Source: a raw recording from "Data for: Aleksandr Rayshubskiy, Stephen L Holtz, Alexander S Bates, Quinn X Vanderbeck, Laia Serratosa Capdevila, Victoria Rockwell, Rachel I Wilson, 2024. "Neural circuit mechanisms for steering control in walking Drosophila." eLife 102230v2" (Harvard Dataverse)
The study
The deposit includes volumetric two-photon imaging of the central complex in living Drosophila, inferred to be tethered on a ball: 177 trials from four experimental and four control flies. Labels suggest GCaMP6f (brighter when calcium rises) in E-PG compass neurons, with pump puffs, presumably of ATP, meant to activate P-EN1 neurons through the ATP-gated channel P2X2.

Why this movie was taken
It is one control trial, inferred to carry the P2X2 transgene without a P-EN1 driver. Top: green is inferred GCaMP6f, magenta is the red detector (source unknown). Bottom: green dF/F of the same field, black-red-yellow-white for 0 to 1.4, relative to each pixel's 20th percentile. It has 250 frames, 0.2421 s apart, over 60.5 s. Inferred puffs at 2.8, 11.7, 24.8, 32.4, 41.6, 47.6 and 57.6 s; substance, dose and site are not recorded. Each frame averages 3 volumes of 16 planes, so depths overlap; images are smoothed, without motion correction, so brain movement can change dF/F, and mottling in dim areas may be noise. The neuropil is not named; scale and orientation are unknown. Walking is not shown.

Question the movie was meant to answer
Without a P-EN1 driver, does the E-PG calcium signal change over the trial, where, and does any change relate to the puff times?

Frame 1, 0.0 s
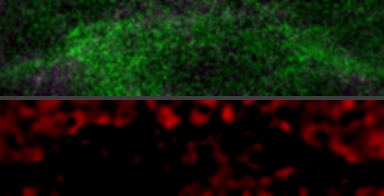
The labelled cells are inferred to be E-PG neurons, the compass neurons of the fly central complex. Other work shows that each E-PG cell links a wedge of the ellipsoid body to a glomerulus of the protocerebral bridge. Recurrent excitation, partly through P-EN neurons, and broad inhibition confine activity to a bump that tracks heading, while P-EN1 cells shift it when the fly turns. Puffed ATP would open P2X2 channels in P-EN1 cells and push that bump. Without the driver, P2X2 should be absent, so this control asks what E-PG calcium does by itself, or in response to the puff's pressure, fluid or ATP acting on native receptors.

Before the first puff, the E-PG processes are in a low-calcium state for this trial. GCaMP6f outlines a diffuse arch, fuller along one flank, yet dF/F there is almost entirely black, meaning near or below each pixel's own 20th percentile. The uneven raw brightness therefore probably reflects neurite density, expression or overlapping depths more than a bump. The weak dF/F mottling lies mostly in dim tissue beyond the arch and in its dark interior, where noise is the likelier source. The arch is probably part of the ellipsoid body's ring, cut off by the field border: in another recording from this fly, a single patch of activity sweeps along the same arch from one flank to the other, as the E-PG bump does around the ellipsoid body (PMC5440168).

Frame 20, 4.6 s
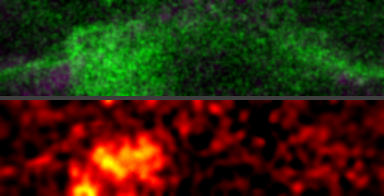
E-PG calcium now rises in one flank of the neuropil and then the other, as expected if a compact group of compass neurons is active at a time. By 2.4 s, just before the first puff, the thinner flank brightens in a broad patch; at 3.2 s, after the puff, its activity reaches toward the arch's interior, and by 3.9 s it has mostly faded. By 4.6 s the fuller flank is strongly active, with GCaMP6f brighter in the raw signal too, so this is probably calcium rather than displaced tissue. The earlier thin bands along the outer edges of both flanks look more like brain movement.

The switch could be a heading bump relocating as the fly turned, perhaps passing through neuropil outside the field, since no continuous sweep is visible. The first patch cannot be a puff response. The second follows the puff by under 2 s, so a mechanical or native ATP effect remains possible, but one coincidence cannot separate it from spontaneous dynamics.

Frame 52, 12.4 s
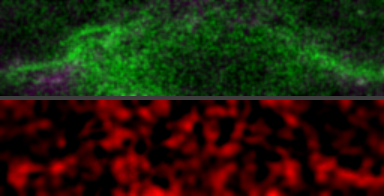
E-PG neurites in the fuller flank peak, hand their activity inward, then fire in a second, longer episode that begins without a puff. The first burst is strongest at 5.1 to 5.4 s and leaves the mid-flank by 6.3 s. Along the field border, calcium moves from the outer base to the inner base and by 7.5 s reaches the base of the arch's interior, weakly. It then returns through the inner base and fills the block again by 8.5 s. This order fits a heading bump that slides along the ring, partly out of the field, and comes back. The rise starts over five seconds after one puff and three before the next, so ongoing compass activity is its likelier cause, which weakens a puff explanation for the 4.6 s patch.

The block exceeds the dF/F scale in places from 9.7 to 11.2 s, with raw GCaMP6f brighter too. Its mid-flank is still near peak at the 11.7 s puff, then collapses between 11.9 and 12.4 s. The outer base had been fading since about 10.4 s, so firing may already have been waning, but the steep fall follows the puff and a puff effect on this offset cannot be excluded. The loss halves in about 0.2 s, faster than the 0.43 s half-decay of GCaMP6f after strong firing in fly larval terminals (PMC4846379), so a focus change may contribute. The other flank gains only thin edge bands, while the brain shifts slightly.

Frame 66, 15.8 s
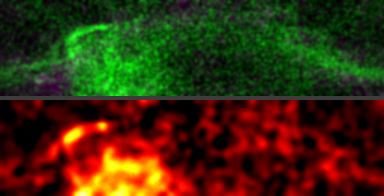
E-PG neurites in the fuller flank flash briefly, shift their activity inward, and then burst abruptly. Just after the silence at 12.4 s the block recovers to a moderate level for a single frame at 12.6 s, about a second after the puff, then drops again. A weaker rise at 13.4 to 13.6 s spans the flank, but most of the calcium lies along the inner base. From about 14 s the outer base empties first, and by 15.3 to 15.6 s the activity is concentrated at the innermost base and the base of the arch's interior, on the field border. By 15.8 s much of the inner flank is strongly active and raw GCaMP6f is brighter. The flank's rim has barely moved in that half second, so displacement is an unlikely cause. The bump probably slid inward along the ring and then jumped or swung back; the other flank shows no comparable patch.

The outer rim brightens as the inner base becomes active and stays bright from about 13.8 to 15.8 s. Movement or focus change may contribute, but calcium in rim neurites belonging to the same E-PG cells is a reasonable alternative.

The burst comes about four seconds after the 11.7 s puff, later than the 4.6 s patch followed its puff, so a consistent puff response looks less likely.

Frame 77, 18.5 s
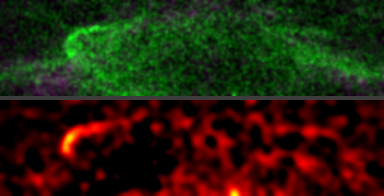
E-PG neurites in the fuller flank sustain their burst for just over a second, then hand it toward the field border with no puff nearby. Their calcium dips at 16.3 s, recovers across the flank by 16.8 to 17.0 s, and by 17.5 s is again mostly confined to the base. The innermost base stays active until about 18.2 s, well after the mid-flank has faded. By 18.5 s the flank is near or below its dF/F baseline, raw GCaMP6f has dimmed, and a small patch lies farther inward, at the base of the arch's interior. This retreat repeats the inward shift before the burst, so the bump is probably moving back and forth along the ring across the border, although weaker firing would look similar in the mid-flank alone. The half-second dip could be a real pause or a brief focus shift.

The rim stays bright while the inner base is active and dims with it after 18 s, so the two may belong to the same E-PG cells. The brain shows almost no sideways displacement as the flank darkens, which makes movement an unlikely cause of the final fall, though a focus change is not excluded. No broad patch appears in the thinner flank. The last puff was at 11.7 s, so this rise and fall favours ongoing activity over a puff response.

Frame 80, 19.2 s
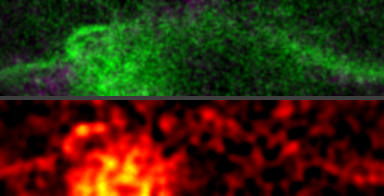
E-PG neurites in the fuller flank start another burst after less than a second of quiet, with no puff to trigger it. The flank is still near baseline at 18.7 s, while a small area at the innermost base stays active; by 19.0 s calcium rises weakly across the inner base, and one frame later it jumps over a broad block reaching the field border. GCaMP6f brightens in the raw signal too while the flank's outline barely changes over that last step, so a real calcium rise is likelier than displacement. A jump within about a quarter second suits this fast sensor reporting a sudden rise in firing.

The first clear activity is again at the base, which fits a bump re-entering across the border, though the same cells resuming firing would look similar. The rest of the arch shows no matching patch, so the activity remains local. It begins seven seconds after the last puff, further favouring ongoing compass dynamics. The rim brightens alongside the base while the brain stays still sideways, so calcium in rim neurites or a small focus change is likelier than displacement.

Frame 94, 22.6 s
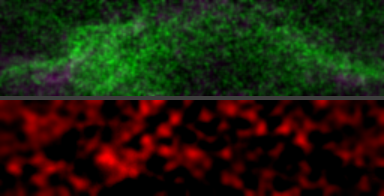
E-PG neurites in the fuller flank carry this burst through a brief dip to a stronger peak, then taper off over about two seconds without a puff. Calcium is still moderate across the base at 19.7 s and dips to less than half its earlier level by 20.0 s. By 20.4 s it nears the top of the dF/F scale in a compact mid-flank block, with a second patch at the outer corner of the base, while much of the inner base darkens. Activity has therefore moved outward from the field border, the reverse of the earlier retreats, as a returning bump would. The block weakens through 20.9 and 21.4 s and is close to baseline at 22.6 s, with raw GCaMP6f dimmer too. It takes over a second to lose half its signal, slower than the sensor's own decay, suggesting firing wound down gradually.

Unlike the earlier retreats toward the base, this activity fades mainly in place, so the bump need not have left across the border; weakening fits at least as well. The flank's outline also shifts slightly, so movement or focus may shape the patch. The other flank gains no comparable patch, so no handover is visible. The whole episode ends before the 24.8 s puff, again favouring ongoing activity.

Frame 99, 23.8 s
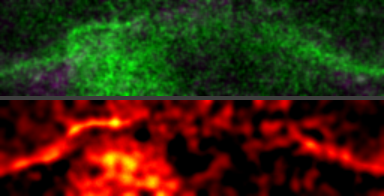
E-PG neurites in the fuller flank stay near baseline until 23.3 s, then start a new burst with no puff to trigger it. By 23.6 s calcium has jumped across the lower flank, from its middle to the field border. By 23.8 s the active block has strengthened and widened toward the arch's interior. Unlike the 19.0 s onset, no weak base-first phase is visible, so these cells may have resumed firing together, although a bump crossing the border within one frame would look similar.

The outer rim brightens in step, as thin bands along both flanks, which probably reflects a shift or focus change of the whole brain. Raw GCaMP6f rises broadly inside the flank, however, which edge movement alone explains poorly, so real calcium entry is likely there. The fly may have moved as the burst began, but walking is not shown.

This onset comes about 12 seconds after the last puff and one second before the next, so activity already under way cannot be credited to the 24.8 s puff.

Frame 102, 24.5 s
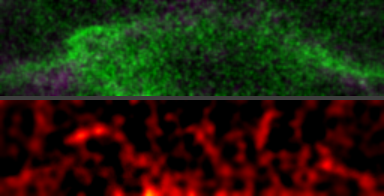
E-PG neurites in the fuller flank end this burst within about half a second of its onset, before the 24.8 s puff, so neither its rise nor its fall can be a response to that puff. By 24.1 s calcium has dropped steeply through the middle of the flank, leaving a patch at the base on the side facing the arch's interior. That patch spreads inward along the field border at 24.3 s and shrinks to a small remnant by 24.5 s. This retreat repeats the 16.3 and 17.5 s pattern and fits a bump leaving across the border, though the basal cells may simply have stopped firing last.

The mid-flank signal halves in about 0.2 s, faster than the 0.43 s half-decay of GCaMP6f after strong firing in fly larval terminals (PMC4846379). The brain also shifts back at this moment, so movement or focus probably sharpens the drop, although it remains once the sideways shift is removed. The rim bands fade more slowly, and part of their brightness here may be movement. The thinner flank gains no broad patch, so no handover is visible.

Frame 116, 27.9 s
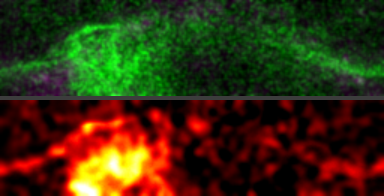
E-PG neurites in the fuller flank give a brief basal burst around the 24.8 s puff, then three seconds later fire in one of their strongest bursts so far. Calcium rises at the inner base in the frame that contains the puff, where a remnant was already present, and about 0.4 s later fills the inner base and reaches moderately into mid-flank. It is nearly gone by 25.8 s. This is the one puff so far with a prompt rise, so a puff-linked effect is possible, but similar brief rises have come without puffs and the remnant shows the area was already active. The base brightens moderately again at 26.2 to 26.5 s and shrinks to a small patch at the innermost base by 27.5 s, while the rim brightens.

By 27.9 s calcium fills the lower flank to the outer base, nearing the top of the dF/F scale. Raw GCaMP6f brightens throughout this block, so although the shoulder changes shape, real calcium entry is likely. The burst is centred outward of the 27.5 s patch, so it is not simply that patch spreading; a bump jump or resumed firing both fit.

Bursts have followed puffs by about two to four seconds, but others came every few seconds without one, so chance timing remains likely.

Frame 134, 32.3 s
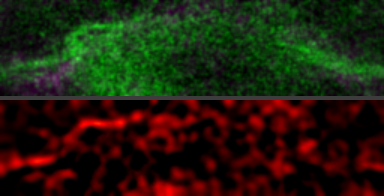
E-PG neurites in the fuller flank sustain their longest active episode so far, at least about 3.5 seconds, with a partial lull in the middle. At 28.7 s calcium is still high and reaches farther toward the shoulder and the arch's interior. It falls to a moderate level by 29.4 s, mostly at the base, and by 30.1 s only patches in mid-flank and the outer base remain. Both strengthen by 30.9 s, and raw GCaMP6f brightens again.

Because mid-flank activity persists through the lull, weaker firing in the same cells fits better than a bump leaving and re-entering. In other work bump strength increases as flies move, so changing walking could contribute.

Between 31.6 and 32.3 s the block falls to near baseline while the rim stays bright in nearly the same place, so firing probably stopped, though a focus shift may add to the drop. The silence precedes the 32.4 s puff, and the other flank shows no clear handover.

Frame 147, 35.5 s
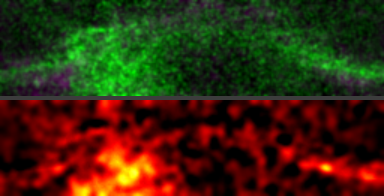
E-PG neurites in the fuller flank stay quiet through the 32.4 s puff and for about two seconds after it, then resume firing in another strong burst. The silence deepens at 33.3 to 34.0 s, when nearly the whole flank lies at or below baseline and raw GCaMP6f dims. Because calcium was already falling before the puff, and the brain sits slightly displaced through this stretch, ongoing quiescence plus a focus shift explains this better than puff-driven inhibition.

Weak activity appears in mid-flank and base at 34.5 s and is still modest at 35.0 s. By 35.5 s calcium is high from mid-flank to the field border, while the shoulder is little changed, so a sudden increase in firing is likely. The thinner flank gains only a narrow outer band. The brain is not displaced sideways at that moment, so calcium in E-PG neurites leaving the ring, or a focus change, is likelier than movement.

This burst follows its puff by about three seconds, as at 27.9 s. That repeat keeps a delayed puff effect possible, but similar unprompted bursts still make chance plausible.

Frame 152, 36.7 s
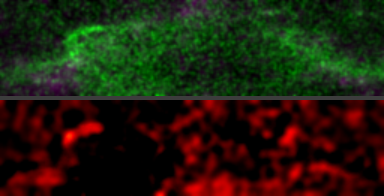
E-PG neurites in the fuller flank end this burst within about a second, and their activity drains toward the arch's interior. Calcium is still high at 35.7 s, with its strongest spots at the outer and inner base. Mid-flank and outer base step down through 36.0 and 36.2 s and reach near baseline by 36.4 s, but the innermost base stays active until about 36.2 s. By 36.7 s the flank lies at or below baseline from shoulder to border, and raw GCaMP6f dims too. This graded fall fits firing that stopped early in the outer cells, followed by calcium clearance and sensor decay.

As the flank empties, a weak signal appears along the base of the arch's interior, from about 36.2 s, and is clearest at 36.7 s. The sequence from outer flank to inner base to interior suggests the bump is shifting inward to neighbouring cells, although the last patch is faint and lies in dim tissue. The rim sharpens and the other flank's outer band changes, so a focus change could also add to it.

The end comes about four seconds after the last puff and five before the next, so no puff marks this offset.

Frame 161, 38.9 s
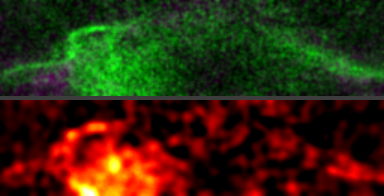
E-PG neurites in the fuller flank stay silent for about a second, then build a strong burst that recruits from the base upward. The faint activity at the base of the arch's interior persists through 36.9 and 37.4 s, even as the rim band disappears, so it does not simply follow the rim's movement. It then lies nearer the flank at 37.9 s, reaches the flank's inner base at 38.1 s, and spreads into mid-flank by 38.4 s. By 38.9 s calcium fills the flank, reaching the top of the dF/F scale at the outer base, while the interior is quiet again.

This order modestly strengthens the earlier idea that the bump shifted inward and then returned, probably as heading changed, though the interior signal is weak enough for noise or focus to mimic it. The flank burst itself is secure, since raw GCaMP6f brightens throughout. It starts nearly six seconds after the last puff and before the next, again favouring ongoing activity.

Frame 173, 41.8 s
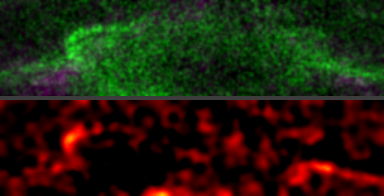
E-PG neurites in the fuller flank drive this burst to one of the strongest peaks so far, then empty it toward the arch's interior. Calcium exceeds the dF/F scale over much of the block at 39.4 to 39.8 s, and raw GCaMP6f confirms a real rise. The shoulder rim fades while the thin band beyond the flank brightens sharply with the block. The brain is not displaced sideways then, so this band is probably E-PG axons leaving the ring and carrying the same activity, although a focus change may add to it.

By 40.3 s activity has dropped steeply in mid-flank and outer base just as the innermost base, dark at the peak, becomes active; at 40.8 s the remnant lies mainly at the inner base, and by 41.3 s a small compact patch lies farther inward at the field border, persisting weakly at 41.8 s as the flank goes dark. This repeats the 36 to 37 s sequence, strengthening the idea that the bump shifts to neighbouring cells, probably as heading changes.

Both the decline and the new patch precede the 41.6 s puff. The other flank's band brightens at 41.8 s, just after it, but its outline also changes, so its cause is uncertain.

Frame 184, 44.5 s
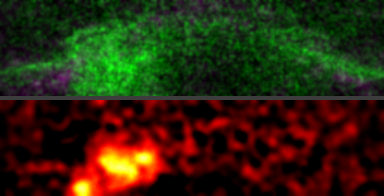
E-PG neurites in the fuller flank stay quiet for about a second after the 41.6 s puff, then build a burst in two steps. At 42.3 s the flank is near baseline and the inward patch has almost gone. Weak calcium appears across the base at 42.8 s, becomes moderate there by 43.2 s and spreads upward at 43.5 s. It holds or dips slightly at 44.0 s, then jumps to the top of the dF/F scale in mid-flank by 44.5 s, with a separate hot spot at the outer base. As it does so the innermost base goes dark, so activity moves outward from the field border. Raw GCaMP6f brightens while the rim signal fades, so real calcium entry is likely.

The bump may have returned from the inward cells, but the patch fades before the flank lights up, so this return is less traceable than the one near 38 s. The other flank's band is mostly gone by 42.3 s although the brain has not shifted back, so sideways movement does not explain its brief brightening.

This is the third puff in a row followed by a strong burst about three seconds later. That keeps a delayed, P2X2-independent effect possible, but unprompted bursts every few seconds make chance plausible too.

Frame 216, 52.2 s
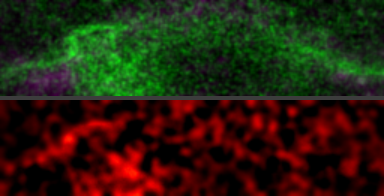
E-PG neurites in the fuller flank let their burst subside, then fire a moderate burst about two and a half seconds after the 47.6 s puff. After peaking near 44.7 to 45.2 s, calcium is still moderately high across the block at 45.7 s, but it is near baseline at 47.0 s and only partly recovers by 47.6 s. No clear inward patch accompanies the fall, so weakening or a bump leaving the field fits at least as well as the inward shift seen near 41 s.

After the puff, activity drops by 48.4 s and stays mostly faint. At 49.8 s it rises in mid-flank, and from 50.1 to 50.5 s a compact block and the outer base reach about half the dF/F scale, with raw GCaMP6f brighter, before falling back near baseline by 51.0 s. This short burst is weaker than the three that followed the earlier puffs but comes at a similar delay, so a delayed puff effect stays possible; bursts without a recent puff keep chance a fair explanation.

By 52.2 s calcium rises modestly from mid-flank to base, with raw GCaMP6f somewhat brighter, probably a weak return of firing. The sharper rim suggests that focus may also contribute.

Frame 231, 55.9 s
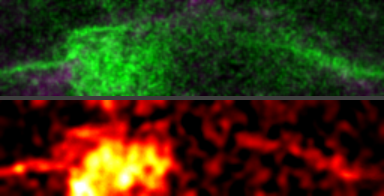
E-PG neurites in the fuller flank let their weak activity lapse, then fire a strong two-peaked burst that no puff prompts. By 53.0 s the flank lies at or below baseline, so the modest rise at 52.2 s was brief. As it empties, a weak patch appears at the base of the arch's interior, repeating the pairing seen several times before. The patch has weakened by 53.5 s, then shows again farther inward at 53.9 s while the flank is already weakly active, so a clean bump return is not traceable.

Calcium fills the block by 54.7 s, drops to a moderate level in place at 55.4 s, and by 55.9 s reaches the top of the dF/F scale, with raw GCaMP6f following. The dip probably reflects weaker firing in the same cells. The thin band beyond this flank rises with the second peak, as it did near 39.6 s, which suits calcium in E-PG axons leaving the ring; the rim brightens too, and a small focus shift may add to both.

The burst begins at least six seconds after the 47.6 s puff and before the next, again favouring ongoing compass activity.

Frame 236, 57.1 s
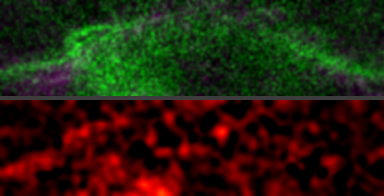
E-PG neurites in the fuller flank drive the second peak to one of the strongest levels of the trial, then shut down within about half a second. At 56.1 s calcium exceeds the dF/F scale over much of the block, with raw GCaMP6f also bright. It eases only modestly through 56.4 and 56.6 s, then falls to a moderate level by 56.9 s and near baseline by 57.1 s. That slow-then-steep course probably means firing weakened first and then largely stopped, leaving the sensor to decay. The fall remains when the brain's small sideways shifts are removed, and the thin band beyond the flank dims with it, as axons of the same cells would; a focus shift could still steepen the last step.

A weak remnant stays at the inner base by the field border, as in earlier retreats. A bump leaving that way is possible, but the steep fall occurs across the block, and no handover to the other flank is visible.

The collapse precedes the 57.6 s puff, which therefore cannot have caused it.

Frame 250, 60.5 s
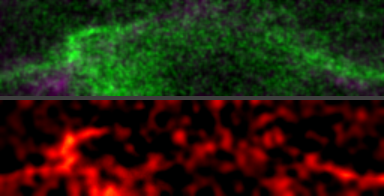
E-PG neurites in the fuller flank fall silent within a second of the 57.6 s puff, then regain calcium mainly along their base. The block was already near baseline at 57.6 s, though a patch at the inner base brightens briefly at about 57.8 s before fading. By 58.3 to 58.8 s the flank is at or below baseline with dimmer raw GCaMP6f, so this silence largely continues the earlier shutdown, while weak activity lies at the base of the arch's interior. From there a patch strengthens at the inner base by 59.3 s; at 60.0 s activity spans the inner and outer base while mid-flank stays quiet, and by 60.5 s it is weak. This fits a bump returning along the field border. The rim and the other flank's band brighten at the same time with little sideways movement, as they have when the inner base was active before, so calcium in related neurites or a focus change is likelier than displacement.

No full-block burst follows this puff before recording ends about three seconds later, though a later one could be missed. Across the trial, E-PG calcium changes repeatedly, mostly in this one flank. Bursts occur with and without puffs, favouring ongoing compass activity, but one trial cannot exclude a weak puff effect.

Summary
E-PG compass neurons normally hold a local calcium bump that tracks heading, kept up by recurrent excitation and confined by broad inhibition. The labelled cells here are inferred to be E-PG, and the arch is probably part of the ellipsoid body's ring. They begin with calcium near baseline (0.0 s). The thinner flank shows the only broad patch outside the fuller flank, at 2.2 to 3.6 s. After that, activity recurs in the fuller flank: near 4.4 to 6, 8.3 to 12, 15.8 to 17, 19.2 to 22, 23.6 to 24.1, 27.7 to 32, 35.3 to 36, 38.4 to 40.6, 43 to 46, 50.1 to 50.5 and 54.5 to 56.9 s, with brief basal activity near 25.3 and 59.3 to 60.0 s. Between bursts the block falls near baseline, as at 32.3 and 41.8 s. Raw GCaMP6f brightens in the main bursts, and they remain when small sideways brain shifts are removed, so calcium probably rises. Several times activity slides from the flank through its inner base toward the arch's interior, or back, as a bump moving with heading would; at other times it strengthens and weakens in place. Without walking data, the movie cannot link either to behaviour.

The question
Partly answered. E-PG calcium clearly changes, mostly in the lower and middle fuller flank (compare 0.0, 19.2 and 32.3 s). No reliable puff relation is established. Bursts began without a recent puff near 8.3, 19.0, 23.6, 38.1 and 54 s. Strong bursts came about three seconds after the 24.8, 32.4 and 41.6 s puffs and a moderate one 2.5 s after 47.6 s, but only basal activity followed 57.6 s before recording ended; that delayed rise is no larger than puff times moved at random would often give. Activity is low about a second after most puffs, more than random timing would usually give. It was often already falling, however, and the dip did not recur in two trials from another control fly. Only the collapse just after 11.7 s began from a high level. Two recordings of this fly with no puff logged also show repeated bursts. This favours ongoing dynamics over a reliable puff response, but leaves a weak, P2X2-independent effect possible, and one trial cannot show what P-EN1 activation would add.

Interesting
1. The same block fires repeatedly while the other flank rarely joins in. The fly may favour a narrow range of headings, or bump strength may vary with behaviour; in other work E-PG bump amplitude changes with turning speed (PMC5440168). The recurrence is secure; its cause is not. Imaging the whole ring while recording ball rotation would separate position from strength.

2. As the flank empties, activity moves through the inner base to the base of the arch's interior (7.5, 15.6, 18.5, 36.7 and, faintly, 41.3 s), and near 38 s it returns the same way. The bump probably passes to neighbouring E-PG cells, partly outside the field. Confidence is moderate: the order repeats, but the last patch is small and in dim tissue. In another recording of this fly the bump sweeps along the arch in view. Motion-corrected, plane-resolved imaging with a larger field could trace it.

3. The thin band beyond the fuller flank brightens with the block (39.6, 56.1 s), while the rim and the other flank's band follow the inner base more closely (17.5, 59.3 s). These links persist after sideways shifts are removed, so the bands are probably E-PG neurites carrying activity of different wedges. Movement does explain the bands before 1.5 s and probably part of those near 23.8 s, and focus change is not excluded. Coexpressing a calcium-insensitive red protein in the same cells and filming the fly would test this.

